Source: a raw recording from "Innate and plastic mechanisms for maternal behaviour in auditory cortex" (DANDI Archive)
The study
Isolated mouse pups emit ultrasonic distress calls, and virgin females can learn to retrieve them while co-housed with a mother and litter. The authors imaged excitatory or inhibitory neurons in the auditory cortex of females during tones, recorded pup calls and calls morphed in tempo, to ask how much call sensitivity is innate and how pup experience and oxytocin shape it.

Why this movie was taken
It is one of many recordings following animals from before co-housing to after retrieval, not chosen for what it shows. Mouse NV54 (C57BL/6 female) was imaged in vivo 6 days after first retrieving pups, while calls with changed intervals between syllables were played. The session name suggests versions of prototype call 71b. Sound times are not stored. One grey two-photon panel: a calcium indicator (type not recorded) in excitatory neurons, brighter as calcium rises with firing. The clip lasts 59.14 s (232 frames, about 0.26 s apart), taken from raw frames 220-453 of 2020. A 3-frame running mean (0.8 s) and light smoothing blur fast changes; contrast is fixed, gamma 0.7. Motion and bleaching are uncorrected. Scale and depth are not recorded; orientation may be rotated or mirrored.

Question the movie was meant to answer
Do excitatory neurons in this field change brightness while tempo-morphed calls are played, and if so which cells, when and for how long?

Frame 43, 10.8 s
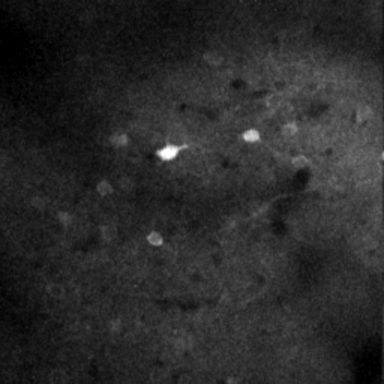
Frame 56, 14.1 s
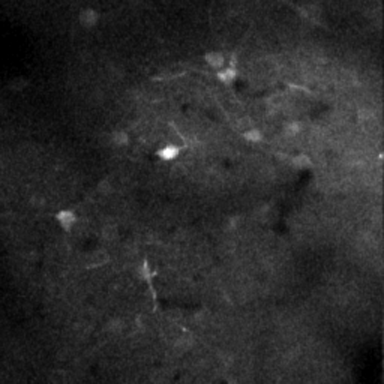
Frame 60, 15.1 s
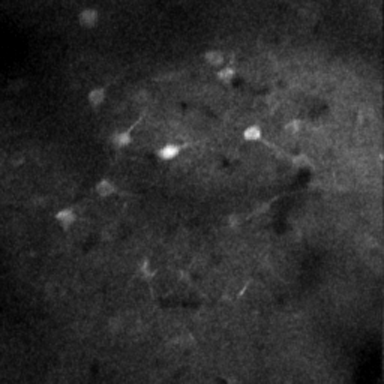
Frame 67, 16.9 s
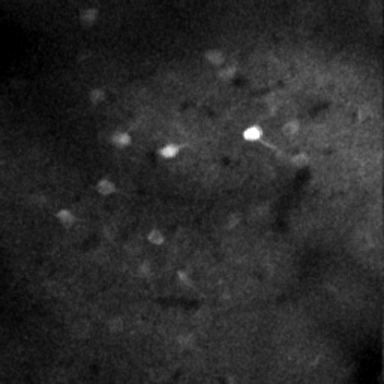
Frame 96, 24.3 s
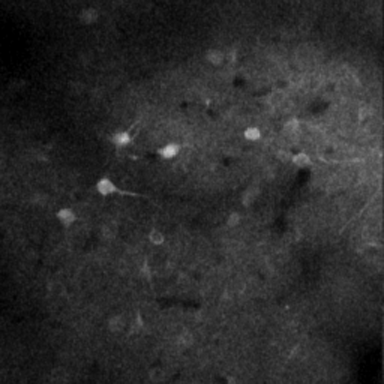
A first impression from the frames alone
On-schedule responder: onset is regular but response length varies, longest in cycle 2 and shortest in the last two cycles. Frames and notes show six rises with half-rises at 5.4, 15.4, 25.9, 35.8, 46.1 and 56.6 s. Time in saturation runs roughly 3.3, 4.6, 2.5, 2.6, 1.7 and 1.5 s. If each rise is one call presentation (inference), a fixed onset with changing length could encode the altered syllable gaps, since a slower train lasts longer. It could also be adaptation to repetition, or a drop in arousal. The onset steps differ only by about 10.0-10.5 s, little more than frame sampling and averaging allow. This is the only feature in the clip that might carry tempo information, and the notes treat the duration only as a range.

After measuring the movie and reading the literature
Saturation time is not call length
One auditory-cortex neuron brightened in 6 of 6 cycles of 10.24 seconds, probably at each replayed pup call, but its time in display saturation did not follow the call lengths suggested by the file name, while the timing of two unsaturated signals (its dendrite and one dimmer neuron) partly did.

A neuron in auditory cortex of a female mouse, six days after she first retrieved pups, brightens six times in a minute. The first reader noticed regular onsets and uneven saturated spells. Both are real. Onsets fit a 10.253 s period, residuals at most 0.10 s, on raw frames 240, 280 and so on. Clipped spells last 2.82, 4.35, 2.30, 2.05, 1.02 and 1.28 s. Field brightness is flat; only the third cycle is disturbed by motion.

The deciding tests cannot be run here: sound times are not stored and only six of about fifty trials are shown. That the rises are calls is inferred, strongly. The same cell, recognised by its dendrite and a vessel, rose in 6 of 6 cycles on the same 40-frame grid five days earlier, and the field of one control mouse locks to it too, though two other mice show it weakly or not at all.

Does length carry tempo? Not the length the reader measured. The session name lists 1200, 800, 1400, 1800, 600. I take these as call lengths in milliseconds, played in that order; this is untested. Saturated time is unrelated to them (r = -0.08) and falls with trial number (r = -0.80). The fall is not general: the earlier tempo recording lacks it, and the cell's unclipped dendrite does not shorten. Response size, a variable slow tail and clipping suffice; adaptation and arousal cannot be separated.

Two unclipped signals do better. A dimmer second neuron falls to half height 1.76 s after onset for the presumed 600 ms call and 3.12 s for 1800 ms, with the presumed 1200 ms repeats at 2.49 and 2.59 s (r = 0.96, 2 of 120 orderings as good). The target's dendrite gives r = 0.92 (2 of 120). Frame averaging would spread identical responses by at most about 0.6 s, against 1.36 s seen.

Other measures disagree. The second neuron's half-width matches poorly (17 of 120) and its rise is late in two cycles, so its response is shifted as much as lengthened; the dendrite's peak time does not match (35 of 120), and a wider dendrite region weakens the fit. At 24 h, where the order is only assumed, four measures of both cells rank 4 of 120 together, but the second neuron's fall is 19 of 120 and one dendrite measure is at chance.

So I hold offset timing at 42%, for two neurons in one animal, chosen after seeing the data. Rat cortical units are known to follow time-warped calls (PMC4073926). The source abstract reports responses generalised across intervals; the paper could not be opened.

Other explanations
1) Saturation time encodes call length: r = -0.08 with the listed lengths; presumed repeats (cycles 1 and 6) differ, 2.82 and 1.28 s. Not excluded if the order differs from the file name. About 10%.
2) Adaptation to repetition. For: r = -0.80 with trial number. Against: cycle 2 is longest; 24 h movie does not decline (clipped 2.05, 2.82, 0.26, 3.33, 2.56, 2.56 s, last cut by the clip end); dendrite half-width r = 0.24 with order. About 30% as main cause of the decline.
3) Falling arousal: motion peaks in cycle 3 without steady fall; no pupil or running record, untestable. About 20%.
4) Clipping alone: same pattern at the 7,000 level. About 10%.
5) Bleed from the upper cell: possible in cycle 3; that cell is off the grid.
6) Internal 10 s rhythm: same absolute phase 5 days apart and in another mouse. Below 5%.
7) Offset match by chance or choice of measure: comparison made after seeing the data, shared trials, mixed measures, uneven repeat at 24 h. About 35-40%.
8) Averaging: identical responses put through a 3-frame mean, with random phase and noise, give a fall range of 0.31 s (median; 99% 0.60) against 1.36 s seen, so averaging does not produce it.

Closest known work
Nearest opened: PMC4073926. Same: auditory cortex units given tempo-changed ultrasonic calls; some response peaks persist once time is rescaled, so activity follows the stretched call. Differs: rat, spikes, whole-call warping of adult calls x1.5 and x0.67. Left as new here: offset timing of 2 calcium-imaged neurons in one maternal-experienced virgin mouse, with one neuron found on the same grid 5 days apart. PMC13725235 (opened): onset, sustained and offset responses combined in one neuron; mostly 500 ms sounds, no pup calls. PMC5767681 (opened): habituation to repeated sounds in mouse A1, not six trials. PMC7459331 (opened): sparse strong responders after training. PMC5830453 (opened): tagged A1 neurons of mothers answer pup USVs regardless of fine temporal sequence. PMC8387235, PMC13321355 (opened): no such measurement in the passages read. PMC9347310 (not opened, abstract): complex-sound responses stable across days. PMC7677212: source, could not be opened.

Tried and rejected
Saturation time as tempo code: r = -0.08 under the listed order. Adaptation as a general property: absent at 24 h. Clipped soma half-width and fall: unusable where the soma never returned to half height. Rim pixels as unclipped soma: r = 0.45-0.53, p 0.14-0.24. Second neuron's dendrite: r = 0.62-0.79, p 0.04-0.05. Phase-locking vectors: null nearly as high, replaced by the shifted-phase test. Automatic grid-locked clusters, main: 3 of 6 with p at most 0.05 (0.92, 0.90, 0.84), two more positive (0.84 p 0.09, one trial missing; 0.42 p 0.18), clipped target cluster -0.39; 24 h: 0 of 4 at p 0.05.

